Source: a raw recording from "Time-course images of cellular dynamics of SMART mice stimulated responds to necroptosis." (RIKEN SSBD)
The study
The authors use transgenic mice expressing SMART, an ECFP/Ypet FRET sensor built on a fragment of MLKL and designed to report RIPK3-MLKL activation in necroptosis. Primary peritoneal macrophages and embryonic fibroblasts were filmed in culture, untreated or given cell-death stimuli, some with a RIPK3 inhibitor or on Ripk3 or Mlkl knockout backgrounds.

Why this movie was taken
It is the untreated condition for Mlkl-/- mouse peritoneal macrophages; a companion clip shows Mlkl-/- macrophages given BV6 (IAP inhibitor) plus zVAD (caspase inhibitor). No stimulus was added here. DeltaVision widefield microscope, 60x oil, 37 C. One small cropped field, enlarged 2x to 0.107 µm/pixel (about 43 µm across). 25 frames, 2 min apart, from 24 to 72 min of a longer recording, so earlier and later times are not seen. Grey is summed CFP + FRET fluorescence: it shows cell shape and sensor content, not sensor activation. No FRET ratio is shown. Background was subtracted per frame, with light smoothing, fixed contrast and gamma 0.7. No clock or scale bar is printed.

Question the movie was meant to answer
How do Mlkl-/- macrophages expressing the sensor look and behave over time without a death stimulus, for comparison with treated cells?

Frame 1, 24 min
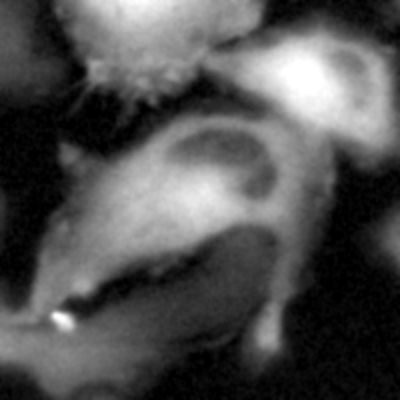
These are peritoneal macrophages, professional phagocytes, spread on a dish and carrying SMART, an MLKL-fragment FRET sensor. In necroptosis, active RIPK3 phosphorylates MLKL, which oligomerises and breaches the plasma membrane. These Mlkl-/- cells lack that executioner, and with no stimulus added, caspase-8 and IAPs should keep RIPK3 quiet anyway. In fibroblasts, SMART's FRET rise also required endogenous MLKL (PMC6203740), so the sensor probably has little to report here even if RIPK3 were active. The clip therefore probes baseline behaviour: whether cells carrying the sensor stay intact and motile. Summed fluorescence cannot show whether the sensor is activated.

The macrophages now look alive and adherent. The central cell is polarised, with a broad body tapering at one end and a long, narrow arm ending in a swollen tip; whether that arm is advancing or being left behind as a tail needs later frames. Its cytoplasm holds the sensor, while the curved, indented nucleus largely excludes it, and the cell is brightest beside the nucleus, probably where it is thickest. A dimmer neighbour spreads as a thin sheet in the bay between body and arm, and a compact, bright cell abuts it on the nuclear side. The macrophage above bears ruffle-like folds and fine filopodia or retraction fibres, signs of a working actin cortex. The retained cytosolic sensor argues against membrane rupture. The intense speck at the tapered end could be an aggregate, vesicle or debris.

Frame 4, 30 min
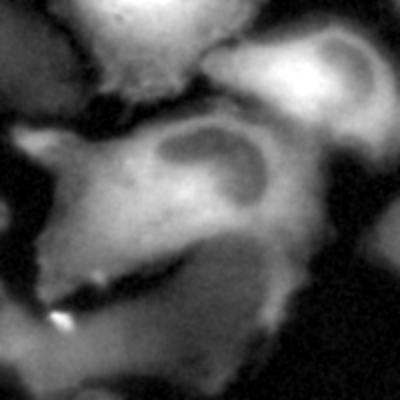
The central macrophage probes its surroundings in short bursts, pushing out and withdrawing protrusions at the free edge opposite its long arm. A ruffle folds up there with a thin process by 26 min, collapses by 28 min, and is replaced at 30 min by a bright, blunt lobe reaching about 5 µm further out, all within 2 minutes. Rac- and Arp2/3-driven branched actin probably powers both attempts, as in other macrophages. The arm holds its length until 28 min, then shortens by roughly 2 µm as its swollen tip merges into a broader base, leaving only a faint veil beyond. It could be a tail releasing its adhesions or an edge between bursts; the cell body has hardly moved, so migration is not established.

The neighbours remodel too: the dim cell's thin sheet spreads outward beyond the bay, while the upper macrophage withdraws its margin and loses most of its fine processes. The intense speck stays put as the central cell's tapered end pulls back, so it probably lies outside that cell. The nucleus still excludes sensor and no cell swells or empties, consistent with intact membranes.

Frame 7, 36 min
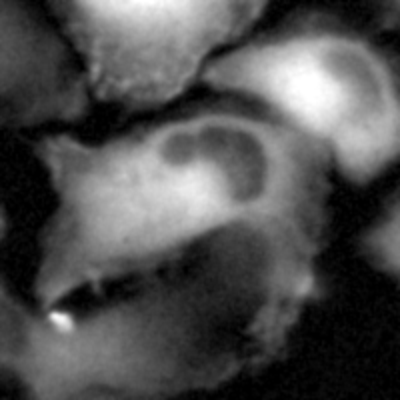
The central macrophage shifts most of its protrusive activity to the arm, which becomes a ruffling edge, while the opposite corner keeps probing with smaller gains. The arm's end frays by 32 min, throws out a loop-shaped fold about 6 µm beyond its tip at 30 min by 34 min, then broadens into a ruffled fan by 36 min. The opposite lobe draws back nearly 3 µm by 32 min, pushes out about 1 µm again at 34 min, and is withdrawn by 36 min, so it behaves as a repeated probe rather than a lasting front. Competing Rac-Arp2/3 protrusions and myosin-driven retraction probably underlie this switch. The loop could be a macropinocytic ruffle, but no sealed vesicle is evident.

The nucleus pinches into two unequal lobes still joined by a neck, probably through cytoskeletal pressure or folding; this does not resemble apoptotic fragmentation. The dim neighbour's sheet pales beside the arm at 34-36 min, probably thinning or drawing back there. The compact bright cell pushes a blunt protrusion into the gap beside the central cell. Cytosolic sensor is retained, so membranes appear intact.

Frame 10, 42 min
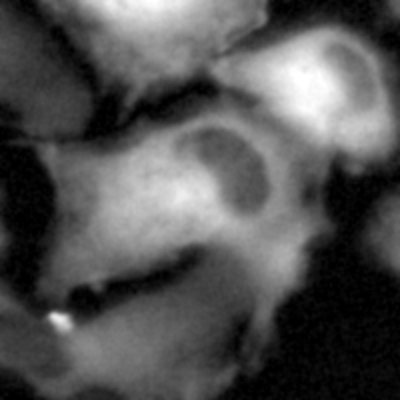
The dim neighbour moves up into the bay as the central macrophage's ruffled fan dies back. The neighbour's cytoplasm refills the bay, its sensor signal there roughly doubling between 36 and 42 min, and a sensor-poor oval, probably its nucleus, enters behind it; the oval's leading edge advances nearly 4 µm in 6 minutes, which suggests a cell carrying its nucleus forward.

The central cell's fan narrows to a ragged strand by 38 min, briefly broadens at 40 min, and is only a wispy process by 42 min beyond a thicker, sensor-rich shoulder. Actin assembly at the tip has probably given way to contraction, leaving the strand held by residual adhesions. The opposite corner extends again by 38 min, but the edge beside it is drawn in and concave, so neither end leads.

The central nucleus loses its neck by 38 min, is notched nearer its middle at 40 min, and is a compact bean by 42 min, shifted roughly 1 µm toward the arm. These rapid reversals support mechanical deformation over apoptotic fragmentation. A sensor-poor spot about 2 µm wide appears in the thin margin beside it, perhaps a macropinosome or a gap between folds.

The compact bright cell withdraws its blunt protrusion, leaving small knobs. No cell loses its cytosolic sensor.

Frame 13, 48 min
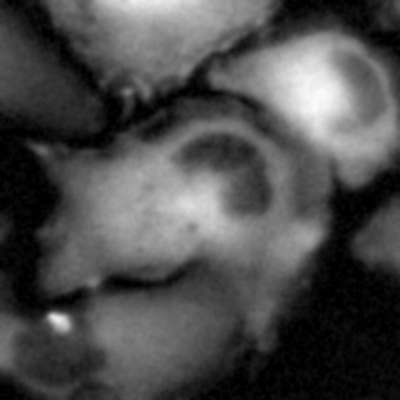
The central macrophage rebuilds a thin lamella around its nuclear side, a further burst of local protrusion in a cell that still goes nowhere. Its margin beside the nucleus is drawn back at 44 min, a rounded ruffle bulges from the shoulder by 46 min, and by 48 min a thin, smooth-edged sheet fills the bay. Actin polymerisation is probably respreading the edge. The sensor-poor spot opens to the outside by 44 min, favouring a gap between folds over a macropinosome. The wispy arm also refills and broadens at its base.

The dim neighbour, by contrast, keeps travelling: the leading edge of its presumed nucleus advances another 3.7 µm, a steady 0.6 µm per minute, and slides past the intense speck. The speck is not carried along, so it probably lies outside this cell too, perhaps as debris on the dish. The gap between neighbour and central cell narrows to a slit.

The central nucleus bends from a bean into a horseshoe around the thick perinuclear cytoplasm, with no fragments. Small sensor-excluding spots become clearer nearby, probably vesicles, though a focus shift could also reveal them. The compact cell puts out its lobe again, and the upper macrophage shows curled processes. All retain sensor, consistent with intact membranes.

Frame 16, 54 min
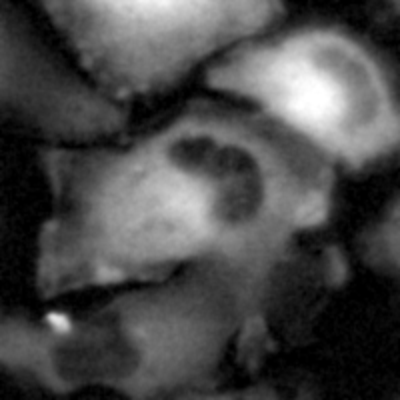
A broad, very thin lamella opens beside the central macrophage's arm, the largest new protrusion in this interval. The arm's tip crumples into ruffled folds by 50 min while a faint sheet appears along its outer flank; the sheet spreads by 52 min and is roughly 8 µm wide by 54 min, with a brighter upright fold at its rim. It is probably dim because it holds little cytoplasm, and Rac-Arp2/3 actin probably drives it. Its owner is uncertain: it emerges beside the central cell's arm, but the dim neighbour is moving the same way and could be sliding under that arm. The neighbour's sensor-poor oval, probably its nucleus, moves about 4 µm in that direction while the intense speck stays put.

The central cell's shoulder compacts into a bright knob at 52 min, then flattens. At its opposite end, sensor-rich cytoplasm draws inward at 54 min while the thin margin stays spread, so the cell redistributes its contents without clearly migrating. Its nucleus pinches hard at 50 min, rounding off one end, eases by 52 min, and is notched toward its other end at 54 min. The lobes stay joined and the notch changes place, which again fits reversible deformation. The compact cell withdraws its lobe. No cell swells or loses its sensor.

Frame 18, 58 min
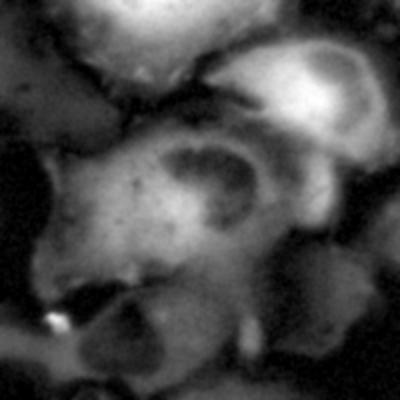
The thin lamella beyond the arm advances and fills, the most sustained front so far. Its rim gains about 3 µm in 4 minutes, first as a thin arc touching the central cell's shoulder at 56 min, then as a broad outer lobe by 58 min. The dim strip behind it is probably very thin cell, with cytoplasm or folded membrane gathering beyond. The lobe is about as faint as the dim neighbour and far fainter than the central cell's body; thinness could explain that, but the neighbour is at least as likely an owner. The neighbour's presumed nucleus moves another 3 µm toward it and narrows to a point, probably as that cell shifts its contents.

The shoulder knob lengthens into a ridge about 8 µm long that meets the compact cell; it could be a ruffle or that cell's returning lobe. The arm's frayed tip condenses into a smooth bulb. The central cell's nuclear-side margin retracts, while cytoplasm partly refills its opposite end at 56 min and draws back again by 58 min. The nuclear notch smooths by 56 min, again favouring reversible deformation. Cytosolic sensor is retained throughout, consistent with intact membranes.

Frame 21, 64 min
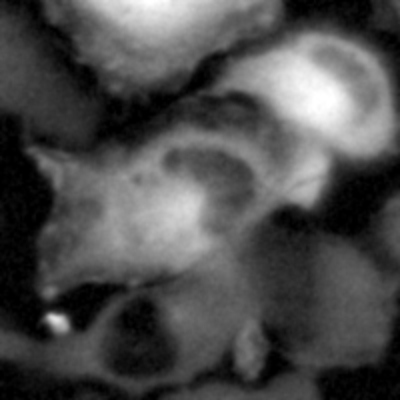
The lamella beyond the arm keeps advancing and thickening, while the central macrophage respreads a second, very thin lamella on its nuclear side. The outer lobe gains another 2 µm or so, and by 64 min it has a broad, smooth rim. The strip behind it, nearly empty at 58 min, brightens several-fold but stays dimmer than the areas on either side, and on its inner side it grades into cytoplasm as faint as the neighbour's. The lobe therefore probably belongs to the dim neighbour, spreading under or beside the arm. That cell's presumed nucleus slows to about 0.2 µm per minute as the sheet fills.

On the central cell's nuclear side, a faint sheet reaches about 4 µm toward the compact cell by 62 min, reversing the earlier retraction. Actin polymerisation probably drives both lamellae. The shoulder ridge shortens into a creased wedge joined to the central cell, which favours a folded ruffle, though overlap with the compact cell remains possible. At the opposite end, cytoplasm draws inward at 60-62 min and partly refills by 64 min, while a corner stretches outward about 2 µm. The arm's bulb loosens into a ragged process again, so it was not a settled tail.

The central nucleus stays in one piece but looks less dark, probably from overlying cytoplasm or focus. The compact cell's nucleus flattens into a crescent. All cells retain sensor.

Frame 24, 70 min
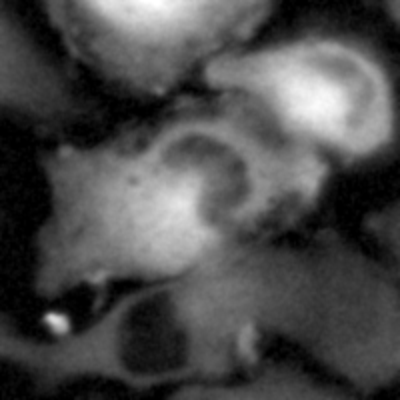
The dim neighbour's front fills into one continuous sheet and advances about 3 µm outward along its lower rim. The dim strip brightens by 66-68 min, so it was probably thin cell that cytoplasm has now entered. The sheet now merges with the neighbour's cytoplasm at similar brightness, while the central macrophage ends in a brighter edge beside its nucleus. This continuity makes the neighbour the likely owner of the whole front, and its presumed nucleus shifts another 1-2 µm toward it.

The central cell cycles its contents at the opposite end. Cytoplasm withdraws to a sharp boundary by 68 min, leaving a ruffled thin margin, then refills it by 70 min, probably as cortical tension relaxes. The outstretched corner retracts to a knob, and the shoulder frays. The nucleus hooks again but stays in one piece.

The compact cell narrows its process beside the upper macrophage to a point, then to a blunt finger. All retain sensor, consistent with intact membranes.

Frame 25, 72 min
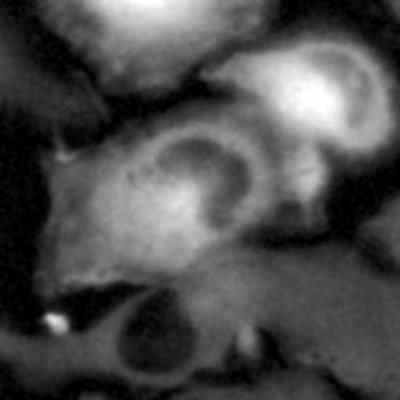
The central macrophage respreads its nuclear-side lamella and ends the clip as it began: remodelling without clear migration. The patchy edge beside its nucleus becomes a smoother, continuous thin sheet within 2 minutes, probably through actin polymerisation. At the far end, the refilled margin keeps most of its cytoplasm apart from a small dim patch, and the corner knob trails a fine process, probably a retraction fibre. The edge facing the speck straightens into a low ruffle.

The creased shoulder wedge now brightens and appears closer to the compact cell, with a dimmer band between it and the central macrophage, so overlap leaves its owner unresolved. The compact cell's finger sharpens to a point. The dim neighbour's presumed nucleus looks rounder, keeping only a slight taper, as if less squeezed.

The horseshoe nucleus remains unfragmented, and all cells retain sensor. Over these 48 minutes, the untreated Mlkl-/- cells thus show dynamic edges without visible lysis, though sensor activation remains untested here.

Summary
Without a death stimulus, caspase-8 and IAPs should restrain RIPK3, and Mlkl-/- cells lack the protein that would breach the membrane. The macrophages stay intact and keep remodelling their edges, probably through competing Rac-Arp2/3 actin assembly and myosin contraction. The central macrophage probes without travelling. The corner opposite its arm ruffles, collapses and shoots out a 5 µm lobe by 30 min, then retracts and re-extends over the next minutes. The arm ruffles into a fan at 36 min that dies back by 42 min, and a nuclear-side lamella spreads at 48 min, retracts by 58 min and respreads by 62-72 min. The dim neighbour is the cell that moves: its cytoplasm refills the bay from 38 min, its presumed nucleus follows, and a broad thin sheet opening beside the central cell's arm at 50-54 min is continuous with it by 66-72 min, so that front is probably its own. The central nucleus pinches, rounds and bends without fragmenting. The upper macrophage loses most of its fine processes by 30 min and later shows new ones; the compact cell repeatedly extends and withdraws its lobe. A further dim cell beside the upper macrophage creeps several micrometres into the gap by 62 min, then draws back.

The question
The movie answers this partly. Unstimulated Mlkl-/- macrophages carrying the sensor stay spread, retain cytosolic sensor and keep remodelling their edges from 24 to 72 min. The frames at 24 and 72 min show the same intact central, compact and upper cells; 36, 54 and 64 min show ruffles, lamellae and reversible nuclear shapes between them. No cell swells, blebs persistently, empties or fragments its nucleus. In the companion clip, Mlkl-/- macrophages given BV6 plus zVAD also stay intact and motile over the same window, so these two fields show no obvious lytic response to treatment; the time of drug addition is unknown. A few cells over 48 minutes cannot establish a death rate or exclude later death. Summed fluorescence says nothing about sensor activation, and in fibroblasts SMART's FRET rise itself needed endogenous MLKL (PMC6203740). Small membrane leaks could escape notice. Any effect of losing Mlkl needs matching wild-type movies.

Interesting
First, the leading edge of the dim neighbour's presumed nucleus advances about 17 µm from 36 to 72 min. It moves at roughly 0.6 µm per minute until 58 min, then slows to about 0.2 µm per minute as the sheet ahead fills, narrowing to a point at 58-64 min and rounding by 72 min. Most of the nuclear movement therefore comes before the sheet is full, so the cell may push or carry its nucleus forward with its cytoplasm rather than only pull it toward a finished front. I am moderately confident of the motion and unsure of the mechanism; membrane and nuclear labels, with myosin or LINC-complex inhibition, would test it.

Second, the central nucleus pinches at 36, 40, 50 and 54 min, at different places along its length, yet is a continuous horseshoe at 72 min. Shape change is clear, although rotation or focus could contribute; perinuclear cytoskeletal force is a guess. Three-dimensional DNA and lamin imaging, with actin or microtubule perturbation, would separate these.

Third, the central cell's arm dwindles to an isolated-looking remnant at 64-72 min as the neighbour spreads around it. It may be retracting, overlapped, or left behind and available for uptake by the neighbour. My confidence is low; differently labelled cells filmed in three dimensions would show ownership and any transfer.

